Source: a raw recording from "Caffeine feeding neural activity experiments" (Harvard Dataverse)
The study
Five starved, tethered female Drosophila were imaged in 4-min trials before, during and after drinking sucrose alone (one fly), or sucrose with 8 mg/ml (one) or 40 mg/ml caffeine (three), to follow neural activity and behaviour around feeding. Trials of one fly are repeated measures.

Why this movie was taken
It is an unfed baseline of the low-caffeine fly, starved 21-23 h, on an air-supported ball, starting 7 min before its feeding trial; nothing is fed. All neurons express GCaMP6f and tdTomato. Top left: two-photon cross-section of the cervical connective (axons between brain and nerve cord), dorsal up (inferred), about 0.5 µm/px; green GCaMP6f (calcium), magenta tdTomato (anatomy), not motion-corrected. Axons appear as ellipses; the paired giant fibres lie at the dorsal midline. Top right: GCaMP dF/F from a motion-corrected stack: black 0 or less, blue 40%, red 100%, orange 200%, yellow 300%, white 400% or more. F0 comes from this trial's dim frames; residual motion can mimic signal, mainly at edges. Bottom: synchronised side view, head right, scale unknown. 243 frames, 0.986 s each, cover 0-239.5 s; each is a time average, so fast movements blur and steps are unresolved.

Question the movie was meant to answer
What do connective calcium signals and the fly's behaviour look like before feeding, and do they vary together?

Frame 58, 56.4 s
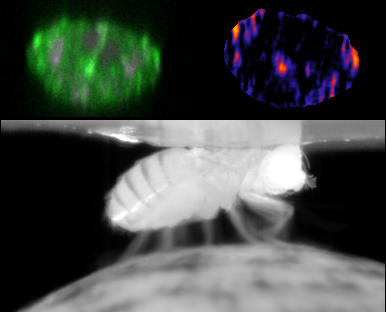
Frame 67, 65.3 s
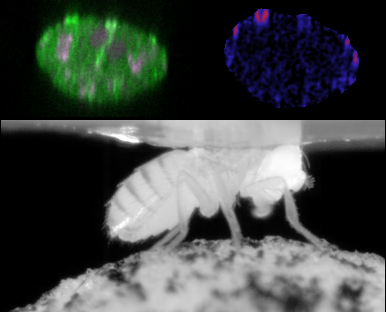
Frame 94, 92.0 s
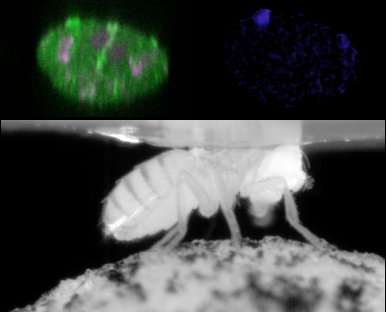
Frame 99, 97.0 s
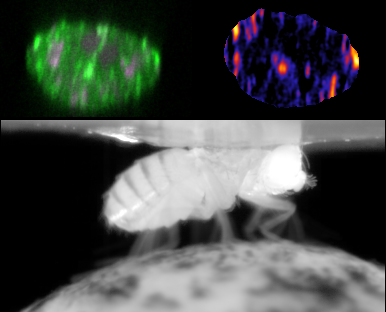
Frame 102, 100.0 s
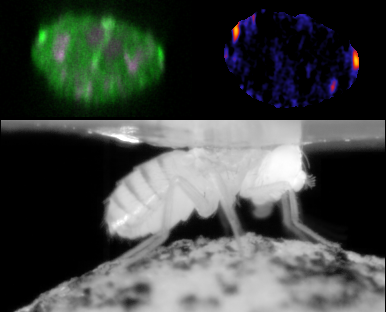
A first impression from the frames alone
The resting flicker pair may follow slow protrusion and retraction of the abdominal tip. The notes found no movement marking most of these episodes. In the close-ups the abdomen looks rounder at 65.3, 68.3 and 88.1 s, when the dorsal patch is raised (its partner is clear at 88.1 s), and its tip protrudes more at 75.2, 81.2 and 92.0 s, when the patch is weak. Guess: these axons carry a slow abdominal motor or stretch signal that leg and ball tracking would miss. Only six frames were compared, and both variables drift slowly, so chance alignment is a serious risk.

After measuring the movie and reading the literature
Resting axon flicker not shown to follow abdomen
In one resting fly, two spots in the neck nerve bundle brighten and fade together while the abdomen slowly changes shape, but across six rest periods the two did not reliably go in step, so the match seen in six frames is probably chance.

Tests that the claim needs and that came out against it or could not be run: the link with tip position across all rests beyond time-shifted controls (failed), replication in this fly's other trials (not offered), and identified abdominal axons at higher speed (not possible here).

What is seen: in one unfed fly, two patches at the edge of the neck connective flicker together at rest (r=0.65, 6 rests, 116 frames). GCaMP there changes three to four times more than tdTomato, so calcium is the better reading, though red covaries at the dorsal patch and focus or bleed-through contributes. The abdomen also drifts in shape, with a sudden protrusion at frames 71-72.

The first reader's six frames mostly line up, although the patch at 92.0 s is not weak. Every-frame measurement of the same rest gives nothing with the tip (rho +0.09 and +0.05). Over six rests the claimed sign appears in 4 of 6 (tip, dorsal patch) and 3 of 6 (tip, partner); no zero-lag tip or area correlation beats shifted surrogates, and thirteen abdominal descriptors predict no held-out rest, whereas each patch predicts the other. Excerpting six frames from two slow drifts is enough to produce the original impression.

Measurements against this reading: the partner patch follows the claim in two rests (-0.57, -0.51), reaches rank p=0.062 overall and p=0.047 at one lag. Power is 0.84 for r=0.4 but 0.57 for r=0.3, worse for fast changes. One-second averaging, a single side view and clipped dF/F could hide a coupling. A weak link is therefore not excluded; it is simply not shown.

Proboscis movement is negatively related to both patches in 6 of 6 rests, but post hoc, not significant after lag correction, and not in the same direction in the sucrose fly. It is a lead only.

Of five other movies, two had usable rests that I analysed. In high-caffeine fly 1 a slow tip trend of the claimed sign vanished after high-passing. In the sucrose fly a dorsal patch covaries with fast abdominal bulging, opposite to the claim (r=0.42), together with body and mouthpart motion; it is mostly one rest of one fly, and the axon is unidentified.

The source paper passages I read describe walking-related fluctuations and caffeine waves, not abdominal shape. The nearest opened paper, PMC10495430, already relates brain activity to abdomen bending. Nothing here is established as new. What drives the flickering pair is untested.

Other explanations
A) Slow abdominal motor or stretch signal, bright when retracted (reader's guess): about 10%. For: the six frames; P2 in two rests; slow tip trend in high-caffeine fly 1. Against; opposite sign in the sucrose fly.
B) Weak fast coupling of the opposite sign: about 10% in this fly. For: P1-area high-passed r 0.17-0.19; frame 91, where both patches and area dip together; sucrose fly. Against: p 0.12-0.23, per-rest r -0.47 to +0.71, partial r 0.12, p=0.28.
C) Pair reduced during proboscis movement: about 25%, a lead that can coexist with the above. For: proboscis change negative with P1 in 6 of 6 and P2 in 6 of 6 rests (not independent); hp r -0.42 (p=0.014), -0.36 (p=0.024); proboscis PCs give R2 0.16, p=0.003 for P1. Against: post hoc among many tests; no lag-corrected significance (p=0.28, 0.09, 0.87, 0.61); partly frames 51-53; sucrose dorsal patch goes the other way (+0.15 with movement, +0.38 with proboscis-area brightness).
D) Motion, focus or bleed-through mimics the flicker: about 10% as main cause. For: rim position, red covariation (r=0.82 at P1), contour area r=0.60/0.55 (partly circular). Against: green change 3-4 times red, local and paired, image shift r only -0.1 to -0.23. Red was not tested for stepping with abdominal shape at P2; at P1 red-area r=0.17.

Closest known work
Nearest opened: PMC10495430 (opened at 'abdom'): brain SCAPE imaging on a ball, regresses activity on abdomen bending and quiescence. Same: abdominal movement as a neural correlate. Differs: brain, discrete bending states, not slow tip shape at rest in the connective. Nothing is left as new here, since the coupling was not shown.
PMC10076225 (opened by passages): ascending neurons encode walking, rest, grooming, proboscis extension; abdomen pose tracked; abdominal-ganglion ANs not targeted.
PMC9605690 (opened by passages): descending populations; few encode rest, none best explained by posterior movements.
PMC6197219 (opened by passages): same preparation and section; left-right pairs correlated (MDN r=0.93), so a correlated pair is ordinary.
PMC9411199 (opened, source): same data, no abdominal analysis in passages read.
PMC7920550 (abstract only): Piezo gut-distension neurons; a stretch signal, not in the connective at rest.

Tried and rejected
Area, tip, left and dorsal edges, shape PCs, derivatives, motion energy, lags to +-6 frames, high-pass windows 5-41, leave-one-rest-out ridge, event-triggered averages (9 peaks): no coupling surviving correction across the tests; isolated p of 0.017-0.047 among dozens were discounted but are listed above. The ventral-edge tracker failed (all NaN) and was dropped. dF/F comes from inverting the colour map, clipped at 0 and 400%. Illumination artefact tested in the sucrose fly: stage r=0.09, background 0.05, thorax 0.35. Not run: other trials of this fly (not offered), power for P2, feeding trial, raw 16 Hz data, cell identification. Searches found no report of a slow resting abdominal signal in the connective; absence in these searches is not proof.

